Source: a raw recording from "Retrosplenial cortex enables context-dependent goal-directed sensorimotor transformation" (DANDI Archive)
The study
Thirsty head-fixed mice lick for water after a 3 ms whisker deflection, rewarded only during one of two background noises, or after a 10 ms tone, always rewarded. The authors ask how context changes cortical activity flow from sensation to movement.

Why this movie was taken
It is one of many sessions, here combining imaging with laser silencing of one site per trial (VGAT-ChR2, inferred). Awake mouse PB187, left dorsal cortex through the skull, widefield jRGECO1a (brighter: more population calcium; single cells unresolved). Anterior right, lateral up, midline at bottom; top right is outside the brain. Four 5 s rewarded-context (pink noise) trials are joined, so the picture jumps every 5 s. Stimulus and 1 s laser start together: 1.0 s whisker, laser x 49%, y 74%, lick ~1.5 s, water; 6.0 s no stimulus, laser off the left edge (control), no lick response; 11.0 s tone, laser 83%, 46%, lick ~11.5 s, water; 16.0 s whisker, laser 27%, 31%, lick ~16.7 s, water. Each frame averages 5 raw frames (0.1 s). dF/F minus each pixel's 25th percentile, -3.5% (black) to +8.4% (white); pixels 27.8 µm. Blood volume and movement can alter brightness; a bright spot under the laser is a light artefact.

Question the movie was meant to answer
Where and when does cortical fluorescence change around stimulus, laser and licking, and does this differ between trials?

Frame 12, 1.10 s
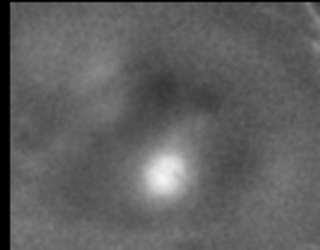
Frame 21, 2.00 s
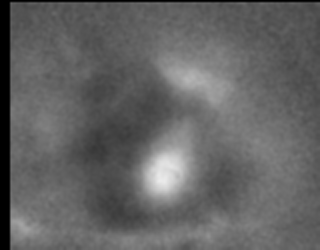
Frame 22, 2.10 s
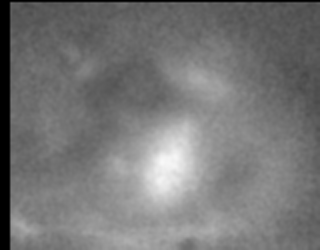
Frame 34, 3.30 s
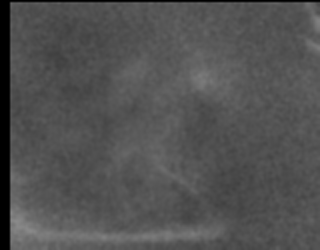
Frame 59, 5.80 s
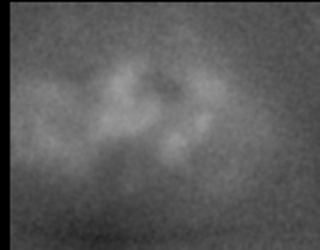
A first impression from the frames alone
Whisker cortex is the relative low point in all three lick trials, whichever site is lit. Seen: this zone is dark around 1.7-2.0 s with a medial laser and around 16.4-17.0 s with a posterior-lateral laser. In the tone trial, with the laser far away in frontal cortex, much the same zone stays darker than its active surroundings at 11.3-12.0 s and still at 13.0-13.6 s, after the light is off. Known: photoinhibition spreads beyond the lit spot. Inference: part of the dip the notes attribute to local silencing may belong to the lick or movement state, with whisker cortex left out of the general activation and the laser deepening this. The tone-trial low is mainly relative, so light may still explain the deeper negative values.

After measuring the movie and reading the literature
Whisker cortex dips follow laser in lick trials
In nine licking trials from three mice, the brain area that senses the whiskers fell clearly below its starting level only in the four where a silencing laser was nearby, and it usually brightened less than tongue, jaw and motor areas, but trials without licking showed that too.

The first reader saw whisker cortex as the dark zone in all three lick trials, whichever site was lit, and suspected a lick-state effect deepened by the laser. The shared low point is not confirmed, and a lick cause is not shown.

What is seen: whisker S1 (wS1) falls in the two whisker trials lit 2.5 and 1.1 mm away (-2.4% and -1.0%) but rises 2.7% in the tone trial, lit 4.2 mm away, as much as orofacial and frontal areas. The tone trial's dark pocket lies anterior-lateral to wS1, and the posterior-lateral trial's lowest point lies behind it.

Across nine calcium lick trials from three mice, wS1 dips by at least 1% in 4 of 4 lit within 2.5 mm and in 0 of 5 with a frontal, off-brain or no laser. The groups stay apart in all 11 analysis variants, barely so without baseline subtraction; within-mouse permutation gives p=0.028, after a post hoc distance split. The likeliest reason is spread of silencing, known for this mouse line and reported as widespread decreases in the source paper. That mechanism is inferred, not tested here.

Measurements against this: the rule fails in no-lick trials, where wS1 falls in 6 of 8 with a distant, off-brain or no laser. The change also tracks the pre-stimulus level (r about -0.75), so regression from a raised baseline contributes. Rebound at laser-off is no larger near the laser than in some control trials. I hold laser spread at 65%.

The relative part: wS1 gains less than the orofacial and frontal areas in 8 of 9 lick trials, for example 3.0% against 6.3% with no laser. But it does so in 8 of 10 no-lick trials too, and the lick versus no-lick difference without a nearby laser is not significant (p=0.13). In PB187 a pocket near (43,31) sits below its surroundings in 11 of 11 trials, lick or not, and is deeper in several active ones. It could be a movement or arousal effect, or fixed anatomy.

Blood and movement are uncorrected; the one tdTomato mouse shows no trough in 2 of 2 lick trials. Frame averaging cannot make these sign differences, but selecting four trials per session may mislead.

Nearest known are the source paper and Li et al. 2019. What remains new is one mouse's pocket. The claim reaches no further than these trials; session averages with lick-matched controls would settle it.

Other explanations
A. Lick state suppresses wS1 below baseline: 10%. Against: wS1 rises in 4 of 5 lick trials without a nearby laser and is flat in the fifth. For: none of the laser-free counts.

B. Regression from a raised pre-stimulus level (trials begin after quiet waiting): 20% as main cause. For: r about -0.75, and falls in no-lick trials. Against: the posterior-lateral trial starts at -0.01 and still falls; near/far lick separation survives without subtraction, but barely.

C. Haemodynamics or movement: 10% as main cause. Against: tdTomato 0 of 2 lick trials show a trough (one mouse, late licks, large edge artefacts), and the medial-laser low ends within about 0.3 s. A contribution to the slow pocket is open.

D. Display contrast around bright laser, limb and orofacial foci: explains the tone-trial impression, because wS1 there rises by 2.7. It does not explain the medial-laser fall.

E. Fixed anatomy or local low gain of the pocket: open. It is below its ring in nearly every PB187 trial, lick or not, though quiet variance is normal.

F. Off-brain control laser is not inert: could add to no-lick falls; untested.

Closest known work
Nearest: PMC13313688 (opened, passages). Same data and same spread of silencing; the passages read do not describe a late wS1 trough.

PMC6892606, Li et al. 2019 (opened, passages): VGAT-ChR2 inhibition of pyramidal cells extends about 1 mm past the activated fast-spiking cells, with rebound at offset. Same: suppression outside the spot. Differs: spiking recordings; here calcium, with lit sites up to 2.5 mm away.

PMC8285666, Esmaeili et al. 2021 (opened, passages): task-related widefield rise in whisker and orofacial motor, PPC and limb areas; its decrease is in orofacial cortex, not wS1.

PMC6859494, Mayrhofer et al. 2019 (opened, passages): wS1 codes cue, tjM1 codes lick direction; cellular, no widefield trough.

PMC8457825 (opened, passages): off-target effects of inactivation in monkey V1.

Left as new: only the PB187 anterior-lateral pocket, one mouse.

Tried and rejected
Laser-off rebound as proof of silencing: rejected, control trials rebound too. One shared low region in all lick trials: rejected; the commonest low place during the laser is (22,42), behind wS1, in 7 of 9. Near/far rule in no-lick trials: failed. Lick-specific relative low: not shown, p=0.13. Dead tissue for the pocket: rejected by quiet SD. Averaging: 5 raw frames (0.1 s), or 15 (0.15 s) in movie 053, plus 0.8 px smoothing blur timing but cannot create a 1% sign difference over 0.4 s. Percentile subtraction sets the zero for each pixel and can alter raw levels, but cancels in baseline-subtracted values. Excerpting is the real risk: four hand-picked consecutive trials per session may not be typical. Seven literature searches found no published widefield wS1 trough during licking, which is weak evidence of absence.

